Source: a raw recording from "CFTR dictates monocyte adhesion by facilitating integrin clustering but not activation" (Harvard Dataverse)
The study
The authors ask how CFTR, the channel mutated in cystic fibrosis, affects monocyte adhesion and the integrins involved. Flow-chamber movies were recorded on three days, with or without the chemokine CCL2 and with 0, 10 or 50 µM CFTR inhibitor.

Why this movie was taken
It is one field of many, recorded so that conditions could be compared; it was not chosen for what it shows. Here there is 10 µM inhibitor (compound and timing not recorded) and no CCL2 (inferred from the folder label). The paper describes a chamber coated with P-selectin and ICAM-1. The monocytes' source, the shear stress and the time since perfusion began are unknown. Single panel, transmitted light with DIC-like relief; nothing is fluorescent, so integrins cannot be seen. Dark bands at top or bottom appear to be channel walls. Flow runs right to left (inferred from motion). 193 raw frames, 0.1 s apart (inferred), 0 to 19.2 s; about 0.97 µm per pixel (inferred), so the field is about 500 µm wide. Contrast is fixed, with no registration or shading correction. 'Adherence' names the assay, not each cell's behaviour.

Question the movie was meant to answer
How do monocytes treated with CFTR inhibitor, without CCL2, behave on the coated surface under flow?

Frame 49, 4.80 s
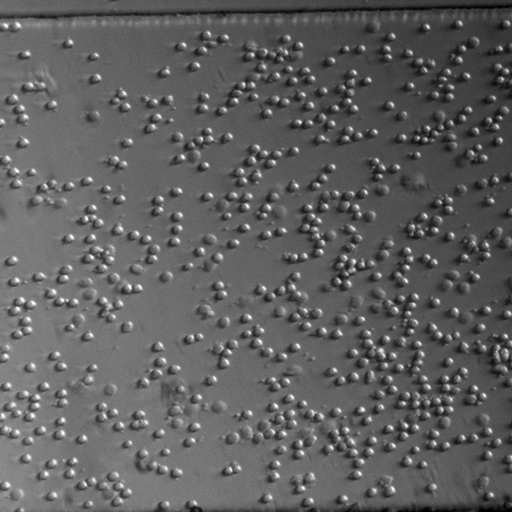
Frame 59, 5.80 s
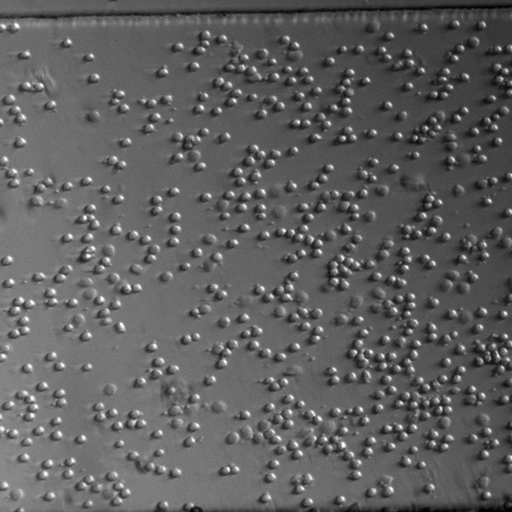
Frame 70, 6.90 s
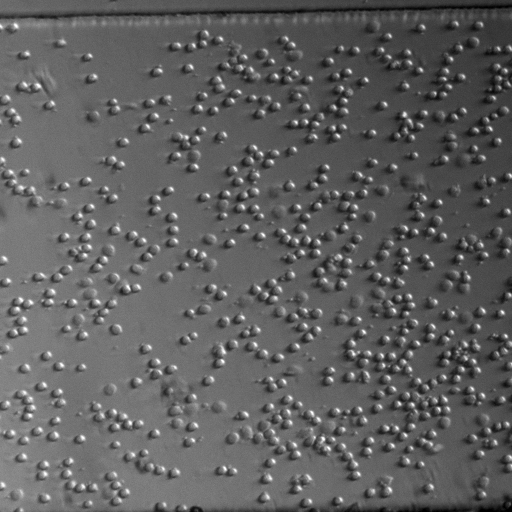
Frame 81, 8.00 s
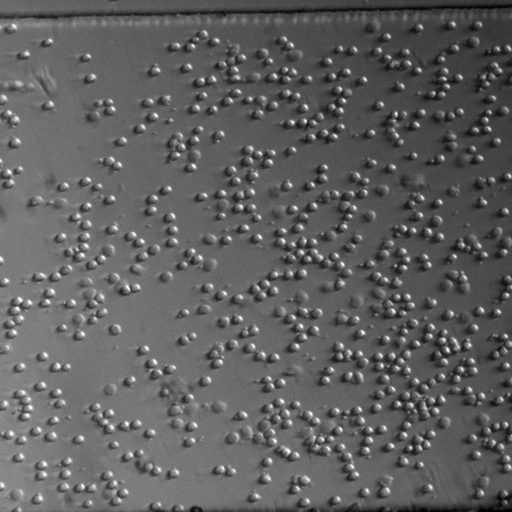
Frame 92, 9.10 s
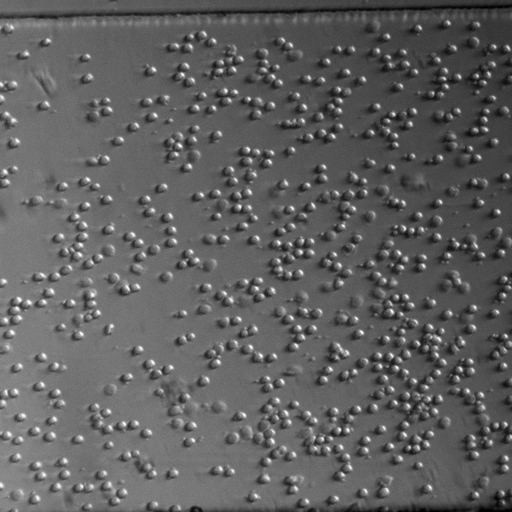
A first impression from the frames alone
Large heaps of rolling monocytes outrun single cells by repeated hold-and-fail steps. Frames: the heap that entered at about 4.2 s stacked, blurred, slipped and was caught several times, averaging about 17 µm/s while isolated round cells crept at about 2 µm/s. Its membership changed along the way. Established knowledge: selectin bonds are short-lived and load-sensitive, and raised cells feel more drag. Inference: the few basal cells carry the whole heap's load, so their tethers fail together. Clustering would then raise transport speed rather than secure adhesion, which the background does not predict.

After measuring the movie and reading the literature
Stacked monocytes move faster in one crowded field
In one crowded flow-chamber movie, monocytes in overlapping piles moved on average about twice as fast as separate cells nearby, and in one pile watched closely raised-looking cells seemed to pass over others that mostly stayed, but how the piles move was not tested.

The question is whether piled-up monocytes travel faster than single cells, and if so how. The tests that would settle the mechanism, height of cells, labelled members and blocked bonds, could not be run, and several measurements cut against a simple answer.

What is seen is real motion in one movie. The stage is stable and no frames repeat. A travelling pile enters at 4.2 s and a ridge of motion continues to 19.2 s at 17.5 µm/s on average, with pauses and jumps. That path may join neighbouring events. Isolated cells creep at about 2 µm/s, and at least two other groups also move fast. Motion is not synchronised across the field.

Stacking predicts speed in this movie. Cells with at least three overlapped neighbours moved 4.5 µm/s against 2.3 for isolated cells, faster in 84% of 101 matched blocks, and against 2.7 for crowded, unstacked cells, faster in 76% of 94. Pile size does not clearly predict speed (rho 0.16, 108 events), though those events were selected for moving. In four sparser movies overlapped cells were slower, and the dense CCL2 movie gave no clear effect. The rule therefore belongs to this field.

How the pile moves is unresolved. In one stretch (frames 88-124), 7 of 9 cells followed throughout, in a box around the pile, moved no more than 8.6 pixels; two moved 20 and 32, and three more were lost. The pile advanced about 40 pixels by eye. Raised-looking cells pass over slower ones and drop beside them. This suggests a relay of upper cells over bound cells. Published shear above an adherent cell, two to three times the upstream value, would help them along.

Against this, only 5 of 12 tracks survived the fast phase, and its footprint looks vacated, as the first reader's failing bottom cells would give. Held cells with three or four overlaps moved no more than isolated ones in the median, but those with five or more did (1.51 against 1.02 µm), large moves rose from 2.3% to 3.8%, and tracks were lost in 11-21% against 2.4%. I put relay at about 55%, collective failure at 25%, and the rest on selection and pre-formed aggregates.

No travelling heap appeared in the 5 other movies, four of them too sparse. No dense untreated movie was available, so CFTR cannot be judged. The source paper could not be opened; the record says nothing of heaps. Leukocytes interacting on P-selectin under flow are known (title cited). What may be new is small: travelling monocyte piles in one field.

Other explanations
1. First reader's model, bottom tethers failing together under the whole load (about 25% as main mechanism; may dominate the fast phase). For: jumps, vacated footprint, 7 of 12 tracks lost there, more large moves and losses in overlaps. Against: 7 of 9 followed tracks near the pile stayed at frames 88-124; no clear area-speed relation. Load and bond failure not measured.
2. Selection: weakly bound, fast cells run into slow ones, so overlap follows from speed (about 15% as main cause, probably a contributor). For: held cells with 3-4 overlaps do not move more in the median. Against: held cells with >=5 do.
3. Pre-formed aggregates, perhaps with platelets (about 5%): fits the ~5-cell group, but it sheds cells and the small particles were not identified.
4. Field-wide pulse: not seen.
5. Tracking or projection error: flow agrees in isolated cells, but a single-plane image cannot prove stacking, and overlap tracking is least reliable.
6. Lane: reduced by block matching.
7. Inhibitor effect: cannot tell; no dense untreated movie.

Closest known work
Nearest opened: PMC3281875 (passages). Same: cells meeting an adherent cell under flow; shear above an adherent cell about 2-3 times upstream, which would speed an upper cell; transient aggregates. Different: neutrophil and tumour-cell pair, flow mapping, no travelling piles or block-matched speeds.
PMC8230032 (passages): tether review; cites by title Walcheck 1996, neutrophil-neutrophil interaction by L-selectin and PSGL-1 amplifying accumulation on P-selectin. Original not opened.
PMC13685610 (passages): monocyte adhesion, no heaps in passages seen.
PMC5663538, PMC7808575: abstract openings only; no heap-speed result there.
Left as new, at most: monocyte piles in one P-selectin/ICAM-1 field moving faster than unstacked neighbours, with an apparent relay in one stretch.
From memory, untested: secondary capture, and slowing of neighbouring rolling cells by shielding.

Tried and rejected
Neighbour count as clump size: tracked median 1-s displacement flat at 1.6-1.7 um for 0-6 neighbours, mean rising 2.0 to 2.9; optical-flow medians rise 1.45 to 2.28. Slip rate in dense areas: partly mislinks (vertical jumps rise 0.0003 to 0.0031; backward jumps penalised by design). Flow >3 px/frame is not more frequent with neighbour count, against a slip-rate rule by clump size. Texture contour mostly marked left-field cells; dropped. Motion components merge neighbours. Area-speed test is limited because events were chosen by motion.
Could processing make it? All raw frames used; ordinary frames show the heaps. But my kymographs collapse 25-90 px bands and can join separate events, so the long 15-s path may be stitched. Stacking is inferred from a two-dimensional image. Frame interval and pixel size are inferred, so absolute speeds are approximate; ratios are not affected.

